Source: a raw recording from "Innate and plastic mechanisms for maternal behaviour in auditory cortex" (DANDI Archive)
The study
The authors image calcium in excitatory or inhibitory neurons of the auditory cortex of female mice while playing pure tones, recorded pup calls, or calls morphed to be faster or slower. They ask how much of the cortex's sensitivity to pup calls is innate, and how experience with pups and oxytocin shape it.

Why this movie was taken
It is one of many recordings made at set stages (naive baseline, first retrieval, 24 h later) in virgin females co-housed with a mother and litter and tested for pup retrieval every 12 h. This C57BL/6 female was imaged 24 h after first retrieving. It is an in vivo two-photon recording of a calcium indicator (name not recorded) in inhibitory neurons; a cell brightens as calcium rises with firing. Pure tones in half-octave steps were played, but sound times are not stored. There is one grey panel, about 3.9 frames per second, 0 to 58.11 s, an excerpt (raw frames 889-1122 of 1450). A 7-frame (1.8 s) running mean and spatial smoothing blur brief events; the fine flickering grain is photon noise. Contrast is fixed; motion and bleaching are uncorrected. The scale is not recorded, and the picture may be rotated or mirrored.

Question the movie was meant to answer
Do inhibitory neurons in auditory cortex change their calcium signal while pure tones are played at this stage, and if so, which cells and when?

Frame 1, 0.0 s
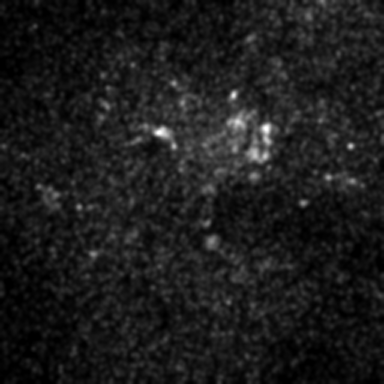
Sparse inhibitory interneurons sit here in the auditory cortex of an awake-or-anaesthetised mouse (state not given), among excitatory cells that carry no indicator and so stay dark. In auditory cortex generally, tones reach interneurons through thalamic and local excitatory input. The interneurons then release GABA onto neighbours, limiting how strongly and how long those fire. Spikes open voltage-gated calcium channels, calcium binds the indicator, and fluorescence rises quickly and decays over roughly a second or so. The experiment asks which of these cells respond to tones a day after this female first retrieved pups, when maternal experience may have changed inhibition.

At this moment a few structures stand out above a dim background. One compact soma gives off tapering processes on both sides, as an interneuron with dendrites in the focal plane would. Nearby, a cluster holds a paler patch beside a brighter, curved, partly hollow profile, probably a soma whose nucleus excludes indicator, or several overlapping neurites. Scattered small spots are probably dendrites or axons crossing the plane, and the faint haze is neuropil plus noise. The darker area below the cluster may be a vessel or unlabelled tissue. Brightness in a single frame cannot separate firing from high indicator expression, so only later change can identify active cells.

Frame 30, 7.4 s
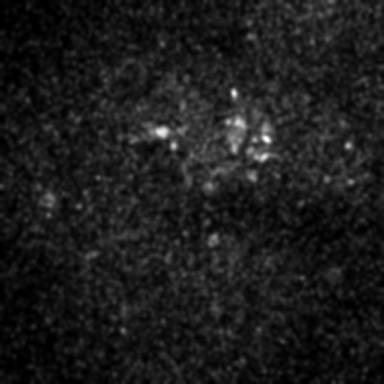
No interneuron here shows a clear calcium transient over these seven seconds. The compact soma stays within about a tenth of its starting brightness, with a shallow dip near 4.6 s, so its calcium and firing probably stay near a steady level, although a few spikes could be lost in the averaging and noise. Without sound times, this cannot be called a failure to respond to tones.

Other structures change more, in opposite directions. Over the first three seconds the upper end of the curved profile loses about two-fifths of its signal while its outer lower point gains about as much. The round spot beyond the dark area dims after about 2.6 s and stays weaker. Between about 4 and 5.5 s the small spot beside the soma and the spot just below the cluster both strengthen by roughly a quarter or more, then fall back. A faint neurite beneath the cluster shows at 3.6 s and again at 7.4 s. Local calcium changes could do this, but a slight drift in focal depth, bringing some processes into the plane and others out, explains it at least as well.

The curved profile now resolves into separate bright points, which weakens my reading of a single soma with a dark nucleus; clustered neurites or boutons are as likely.

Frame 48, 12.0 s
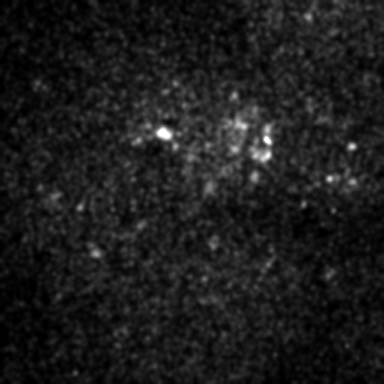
The compact cell body brightens by roughly a third from about 8.2 to 11.5 s and is still bright at 12.0 s. Renewed firing could do this: spikes would let in calcium faster than pumps clear it, and a bright phase without quick decay would need continued spiking. However, its outline changes from stretched to a tight, tilted oval, which spiking would not do. The processes beside it weaken until about 10 s, then begin to return by 11.3-12.0 s while the body is still near its brightest, so dendrites and body do not follow one common signal.

The tissue also slides sideways between about 9 and 12 s, by roughly a sixth of the body's length, in step with the brightening. A shift of the brain relative to the focal plane therefore fits better. The spot above the cluster dims, the faint neurite beneath it disappears, and a distant group of small processes sharpens by 11.3 s. A real calcium rise could still be mixed in, but a tone response cannot be claimed. At its brightest the body is a smooth, compact oval with dendrite-like arms on both sides, so a soma remains the better reading, though a thick neurite crossing the plane is not excluded.

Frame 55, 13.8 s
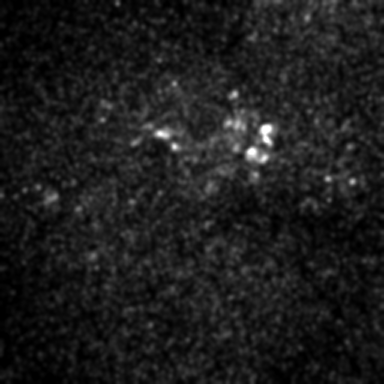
The tissue probably moved back toward its earlier depth, so these changes are weak evidence for firing. The compact body dims and stretches again while the processes already returning beside it sharpen further, reversing most of what happened before 12.0 s, and the sideways slide partly reverses too. Falling calcium could dim the body, but would not restore its shape and arms together. Their sharpening supports a process-bearing cell, though a bent neurite still fits.

Over the same interval, the curved cluster brightens, most at its upper end and at a lower point on the side facing the compact body. The spot above it also strengthens. Meanwhile, the isolated round spot beyond the cluster and a short neurite below the dark area fade. Interneurons firing in the cluster could add calcium there, but losses elsewhere at the same time favour a changed plane. The shift takes about as long as the averaging window, so the real movement may have been abrupt, perhaps when the animal moved. A tone response inside the cluster remains possible but unproven.

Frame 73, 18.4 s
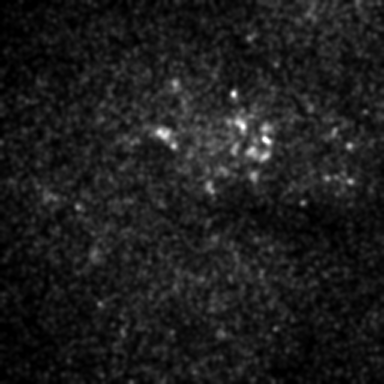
The curved cluster loses much of its signal between 13.8 and about 16 s, the best candidate so far for calcium being cleared after firing. Its inner lower point fades first and its upper end follows over roughly two seconds, while the compact body dims only slightly. That makes the earlier rise look a little more like a real transient than I allowed, although the averaging sets part of this time course and a focal shift is not excluded.

From 16.1 s the cluster does not simply recover. Its middle and outer lower points regain brightness, but the upper end and inner point stay weak, so these parts probably belong to different neurites or lie at different depths. Meanwhile the pale patch resolves into a bright bar, the spot above strengthens, and the compact body broadens as its far arms fade. Such scattered changes in shape favour renewed tissue movement over shared interneuron firing, and none can be tied to a tone.

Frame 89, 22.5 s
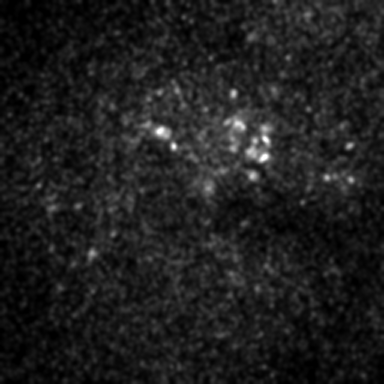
The lower part of the cluster goes through a dip and a rise that could be interneuron calcium falling and then returning with new spikes, but movement again fits better. Its lower points weaken and blur together until about 20.5 s, then sharpen. By 22.5 s the outermost lower point is much brighter and the inner point has returned, leaving a ring around a dark centre. That reopens the possibility of a soma with an indicator-free nucleus, though the separate points still suit clustered neurites.

The compact body stays bright, so its calcium probably changes little. The small spot beside it fades around 20.5-21.2 s, then returns as a distinct point as a far arm reappears. This coincides with the cluster's recovery, as at 13.8 s, which weakens my case for calcium clearance after that time. Meanwhile the spot above the cluster dims, the bright bar flattens into a cap, and the neurite below becomes diffuse. No tone response can be assigned.

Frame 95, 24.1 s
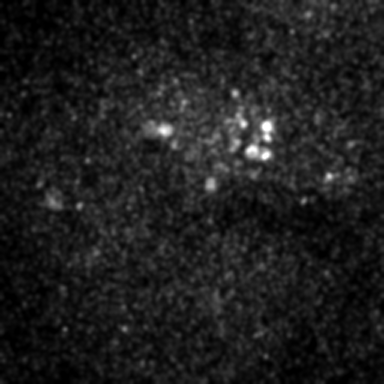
The cluster's upper end and both lower points are bright together, the upper end and inner point rising mostly between 22.8 and 23.8 s, as they did at 13.8 s, and the outer point peaking near 23.6 s. Spikes in one interneuron whose branches pass through these points could raise calcium in them, as could processes lying at a similar depth that enter the plane together. The small spot beside the compact body fades this time, whereas processes there returned at 13.8 s, so the tissue is probably not simply back at that depth, and local firing stays possible.

Movement still explains more of the scene. The tissue shifts between 22.8 and 24.1 s by about a seventh of the compact body's length, the clearest displacement so far, and the haze around the cluster, probably out-of-focus neuropil, is briefly brighter than before. A dim, broad patch appears against the far side of the compact body, the diffuse neurite below tightens into a spot, a distant patch emerges and another spot fades. The body itself changes little in brightness, so I see no clear calcium rise there. The cluster's ring has opened into separate round points, which weakens the hollow-soma reading and favours neurites or boutons. No response can be assigned to a tone.

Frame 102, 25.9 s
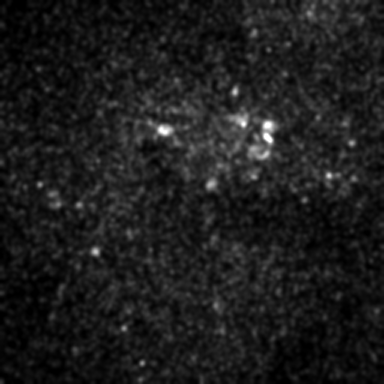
The cluster's neurites change in opposite directions, so tissue movement still fits better than a shared burst of interneuron firing. Its two lower points dim, the inner one most, and merge into a faint curved profile, mainly between 24.1 and 25.1 s, while the middle point next to them brightens and lengthens. The tissue finishes its slide over the same second. The upper end dims only modestly, which weakens my suggestion at 24.1 s that it and the inner lower point share one interneuron's signal. Calcium clearance could dim the lower points, but would not by itself redraw them as an arc.

The compact body stays bright, so its firing probably changes little. The dim patch on its far side gives way to a thin, slanting process, probably the same dendrite coming into focus, which supports a process-bearing cell.

A distant isolated spot brightens from about 24.6 s and persists. A bouton or neurite gaining calcium could do this, but a distant patch splits into points simultaneously, so refocusing is likelier. Neither change can be tied to a tone.

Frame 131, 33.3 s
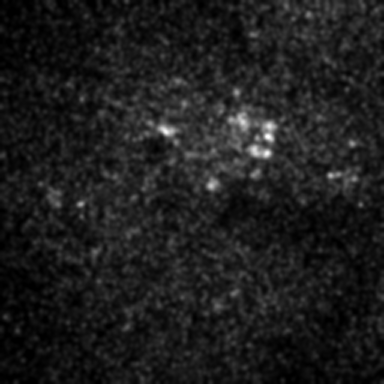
The compact body gives the clearest dip so far, losing over a quarter of its signal as it stretches into a slanting streak by 28.4 s. It recovers partly by 29.7-30.7 s, falls almost as low again near 32.0 s and has partly recovered by 33.3 s. Calcium clearance followed by new spikes could produce these changes, but not the repeated reshaping. The field barely slides sideways until about 32.5 s, so any movement behind the dips was mostly a change of depth, and falling calcium is harder to exclude here than in earlier shifts. My view that this cell's firing changes little is therefore less secure. Its arms arch over a dark, rounded area, possibly a vessel or an unlabelled cell.

In the cluster, the upper end keeps weakening until about 30.7 s and only partly recovers, while the lower arc opens into separate, brighter points by 29.7 s, blurs near 32.0 s and separates again. Their opposite changes argue against a shared interneuron burst. The adjacent patch lengthens, then broadens, and the isolated spot beyond the compact body has faded by 30.7 s; both fit a shifting plane. No tone response can be assigned.

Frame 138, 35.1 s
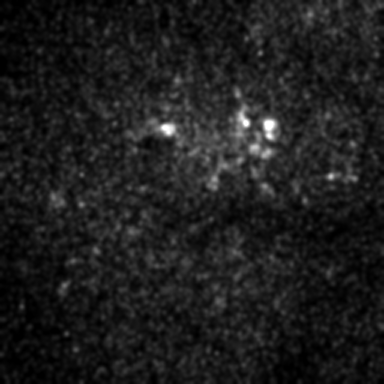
The cluster's upper end and the compact body brighten together, mostly between 33.8 and 34.3 s, and stay bright to 35.1 s. Interneurons firing together could produce such a rise, since spikes admit calcium quickly and the indicator clears slowly. Over the same half second, however, the cluster's two lower points dim and the compact body tightens from a streak into a rounded profile, so an abrupt tissue shift fits better, perhaps with some calcium rise mixed in.

The new plane exposes more of the neurites. The pale patch beside the cluster narrows into a slanting process with a bright point, reaching toward the spot above. The round spot between the cluster and the compact body dims but gains a thin, branching extension, so it is probably part of a dendrite or axon rather than a separate small body. New patches appear below the cluster and far from it. No tone response can be assigned.

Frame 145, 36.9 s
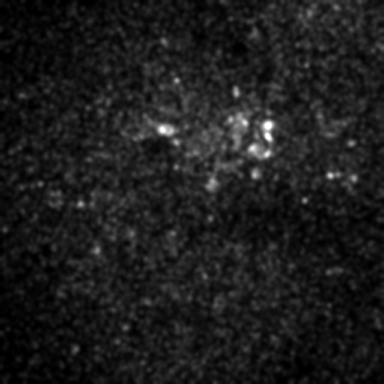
The tissue slides most of the way back, largely by 35.9 s, undoing some of the earlier rise. The compact body lengthens and dims by about a seventh while its arms sharpen over the dark area and the small spot beside it returns, much as at 13.8 s. Calcium clearance alone could dim the body but would not redraw its arms, so the rise near 34 s now looks more like refocusing than firing.

The cluster's lower points brighten and join into a crescent, and the middle point separates clearly from the upper end, which shrinks a little but stays bright. Spikes could add calcium to the lower neurites. However, the slanting process next to them loses its bright point and broadens into a patch, and the spot below the cluster rounds up as its neighbour fades. The crescent keeps a curved soma edge possible, though neurites fit too. No tone response can be assigned.

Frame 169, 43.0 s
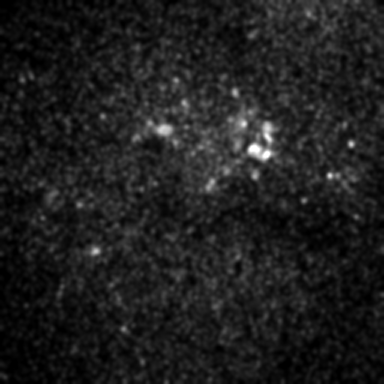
The inner lower point of the cluster brightens between about 37.9 and 39.9 s, dips briefly near 40.4 s, then climbs further until it reaches the display limit by about 42-43 s, the most sustained rise so far. A neurite or small soma could hold this if its interneuron kept spiking, since the rise far outlasts the averaging window. The cluster's upper end fades as the inner point first rises, partly recovers near 42 s and weakens again by 43.0 s, which suits a slow change of depth for the first step. From about 40.4 s, however, the tissue hardly slides, the inner point grows brighter in place, its outer neighbour strengthens too, and the surrounding haze begins to rise. Firing is more credible here than in the earlier changes, although an axial shift is not excluded. The crescent also breaks into two rounded points, which favours separate structures over a single soma edge.

The compact body shows no clear calcium rise: it is slightly dimmer and broader by 43.0 s, and its arms fade around 38.9 s, then partly return over the dark area by 42.0 s. The spot below the cluster blurs and re-forms by 41.0 s, as refocusing would produce. Two distant spots brighten late, one by 41.0 s and one by 43.0 s, but without sound times neither can be tied to a tone.

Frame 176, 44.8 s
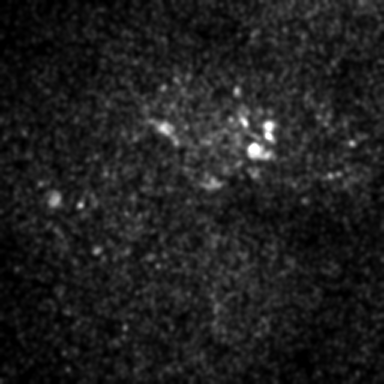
The cluster's upper end regains its signal, mostly between 43.5 and 44.5 s, while the inner lower point stays at or near the display limit, so any further rise there is hidden. Spikes shared by two branches of one interneuron could keep both bright, so the opposite changes before 43.0 s do not show that these points always trade places with depth. The outer lower point nevertheless dims by 44.8 s, so the cluster does not rise as a whole. The haze around the cluster, probably out-of-focus neuropil, is now about a sixth brighter than near 41 s. Because this began before the tissue slid noticeably, a shared rise of calcium in many fine processes is possible, though a depth change could also add haze.

Movement still explains much of the sharper detail. From about 44 s the tissue begins to slide, the compact body stretches into a slanting streak with a clearer arm, the patch beside the cluster tightens into a bar with a thin process running toward the cluster, and the spot below the cluster fades.

Far beyond the compact body, a faint patch becomes a distinct rounded profile from about 44.0 s, possibly another interneuron soma. Calcium entry could brighten it, but its neighbour sharpens and a nearby spot dims at the same time, so refocusing stays likely. No tone response can be assigned.

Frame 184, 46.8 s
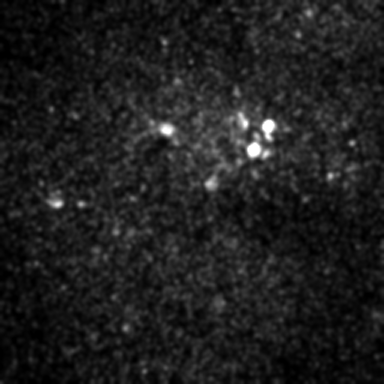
The compact body, the cluster's upper end and the distant rounded profile brighten together, mostly between 45.1 and 46.1 s, while the inner lower point stays at or near the display limit, hiding any further rise. This is one of the broader joint increases so far, and interneurons sharing an input could produce it as spikes admit calcium.

Neighbouring structures change in other directions. The small spot next to the distant profile fades until about 46.1 s and partly returns, a spot farther out disappears, and the cluster's middle point shrinks. The compact body also tightens as its arms re-form over the dark area. Near 34 s the body and upper end likewise rose while the spot above the cluster dimmed, so the plane has probably moved in a similar way again. That shift raised the distant profile by only about a third, however, against more than a doubling now, and the inner lower point weakened then. Movement alone therefore accounts less well for these two, which remain the better candidates for calcium.

By 46.6 s the spot between the cluster and the compact body narrows and shows a faint process toward the cluster, supporting its identity as a neurite. The distant profile has flattened into a cap, making my suggestion of a soma less secure. No tone response can be assigned.

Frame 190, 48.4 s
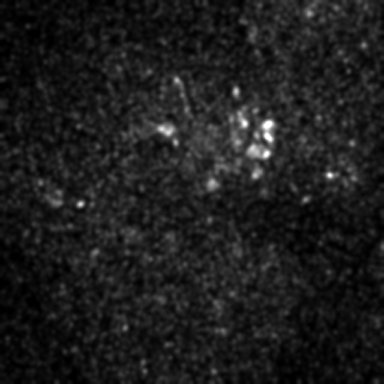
The inner lower point's long bright phase ends, either because its calcium is cleared or because the tissue shifted depth. The point falls from the display limit to a broader, dim patch between about 47.1 and 48.4 s, while the compact body and distant rounded profile dim too, and the surrounding haze sinks back. Calcium clearance after interneuron firing could lower all of these at about this speed, though the averaging sets part of it, and the tissue slides very little. The cluster's upper end stays bright, however, and its middle and outer lower points strengthen beside the fading one, as neurites at different depths would if the plane moved.

A thin, bent, faintly beaded process, probably an axon or fine dendrite, emerges between the compact body and the spot above the cluster from about 47.4 s and persists. Its appearance along its length, together with sharper small spots beside the body, the distant profile and below the cluster, shows that the plane probably did change. The body's share of the joint rise before 46.8 s therefore looks more like refocusing, while falling calcium in the inner point and distant profile stays possible. No tone response can be assigned.

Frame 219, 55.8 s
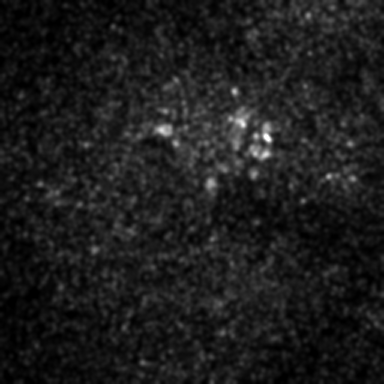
The cluster's outer lower point builds up gradually from about 49 s to 52.7 s. The upper end and, more weakly, the inner lower point join it by 52.5-53.2 s, and all three have dimmed by 54.5 s, which could be calcium entering during interneuron firing and then being cleared. The lower points fuse into a bright crescent at the peak and end as a ring around a dark centre. The spot below the cluster blurs at the peak and rounds up again as they dim, so a depth shift fits at least as well, although the tissue hardly slides sideways. The middle point stays bright while its neighbours first fade, so it probably lies at another depth or belongs to another neurite. The returning ring keeps a hollow soma possible.

The compact body starts this interval dim, regains about a sixth of its signal by 53-54 s and dims again by 55.8 s, roughly in step with the cluster. A thin arm sharpens on its far side from 49.7 to 52.2 s, then fades as the small spot beside it returns. The bent process is lost by 49.7 s and only faintly traceable again at 55.8 s, so its earlier persistence was brief. The distant rounded profile fades by 49.7 s, partly returns around 53.2-54.5 s, then fades again, like tissue moving in and out of focus. No tone response can be assigned.

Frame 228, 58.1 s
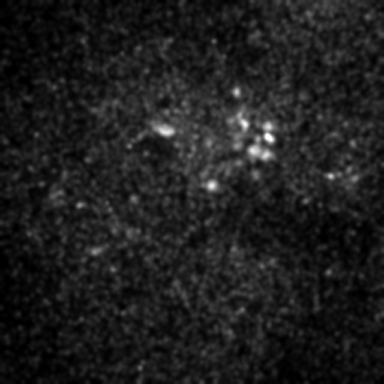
The compact body, the cluster's inner lower point and the round spot between them all brighten by 58.1 s. Interneurons firing together could do this as spikes admit calcium, but tissue movement again fits better. The body stretches into a slanting oval from about 56.8 s, while the small spot beside it fades and a thin, beaded arm sharpens on its far side. That arm, probably a dendrite or axon, strengthens the case for a process-bearing cell.

The cluster's ring closes into a crescent by 56.6 s and then becomes two rounded points, so the hollow-soma reading weakens again. Meanwhile the pale patch narrows into a slanting process, the spot below the cluster dims, and the round spot tightens as a faint process appears toward the cluster, supporting its identity as a neurite.

Across this excerpt, most brightness changes came with reshaping, so no interneuron shows an unambiguous calcium transient. Real responses may be mixed in, but testing for them needs motion correction and sound times.

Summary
Sparse indicator-filled interneurons lie among unlabelled cells in auditory cortex. In auditory cortex generally, sound-driven input makes such cells spike, calcium enters, and released GABA restrains neighbours. The same structures persist throughout: a compact, process-bearing body and a cluster of bright points, probably neurites or boutons, possibly a hollow soma. Their brightness fluctuates, usually with changes in shape. The compact body rises at 9-12 s, near 34 s and near 46 s, each time as the tissue slides sideways. The cluster rises at 13.8 s and fades by 16 s, then again near 24 s during the clearest lasting shift. The inner lower point strengthens from 37.9 s, sits at the display limit from about 42 to 47 s, then fades within about two seconds; the surrounding haze is also brighter near 44-46 s. A broader joint rise, including a distant rounded profile, peaks near 46 s. Neighbouring structures often fade, sharpen or redraw at the same moments, and the field ends displaced by about a fifth of the compact body's length. In awake cortex, depth shifts of several microns are known to change the brightness of small structures (PMC7318612). Tissue movement therefore probably explains most changes, with real calcium rises possibly mixed in.

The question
The movie does not answer this clearly; at most it names candidates. The cluster's inner lower point is the best: its long bright phase begins and ends with little sideways movement, it brightens in place, and it weakened at 34 s when a similar shift raised its neighbours. The distant rounded profile more than doubles near 46 s, against about a third near 34 s, and comes next. The compact body and upper end are weaker candidates, because their rises near 34 and 46 s accompany sliding. However, the outer lower point dims as the inner one stays bright near 46 s, other structures change shape, and depth was not measured, so focus and firing cannot be separated. Without sound times, no change can be called a tone response or a failure to respond. Averaging could also hide brief responses, and one recording cannot show an effect of maternal experience.

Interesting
1. The inner lower point stays bright for roughly eight to nine seconds, its true height hidden by the display limit. Its interneuron might have fired persistently, or the point might have stayed in better focus. In another female of this dataset, one interneuron soma stays bright for about five seconds while keeping its outline, so a long bright phase is plausible. Confidence in firing is low to moderate. Motion-corrected imaging of several depths, with a calcium-insensitive marker, would separate these.

2. The cluster sometimes forms a ring around a dark centre (22.5 and 55.8 s) and at other times separate points. Inhibitory boutons might surround an unlabelled cell body, or one soma might exclude indicator from its nucleus. Confidence is low, especially without a scale. A high-resolution depth stack with a cell-body label, followed by staining for inhibitory synapses, would test this.

3. The compact body's arms arch over a dark, rounded area, visible at 33.3 and 58.1 s. The interneuron may lie against a vessel, where it could influence local blood flow, or against an unlabelled cell. The arrangement recurs, but its identity is a guess. Filling vessels with dye would identify it; relating vessel diameter to motion-corrected calcium would test for coupling.

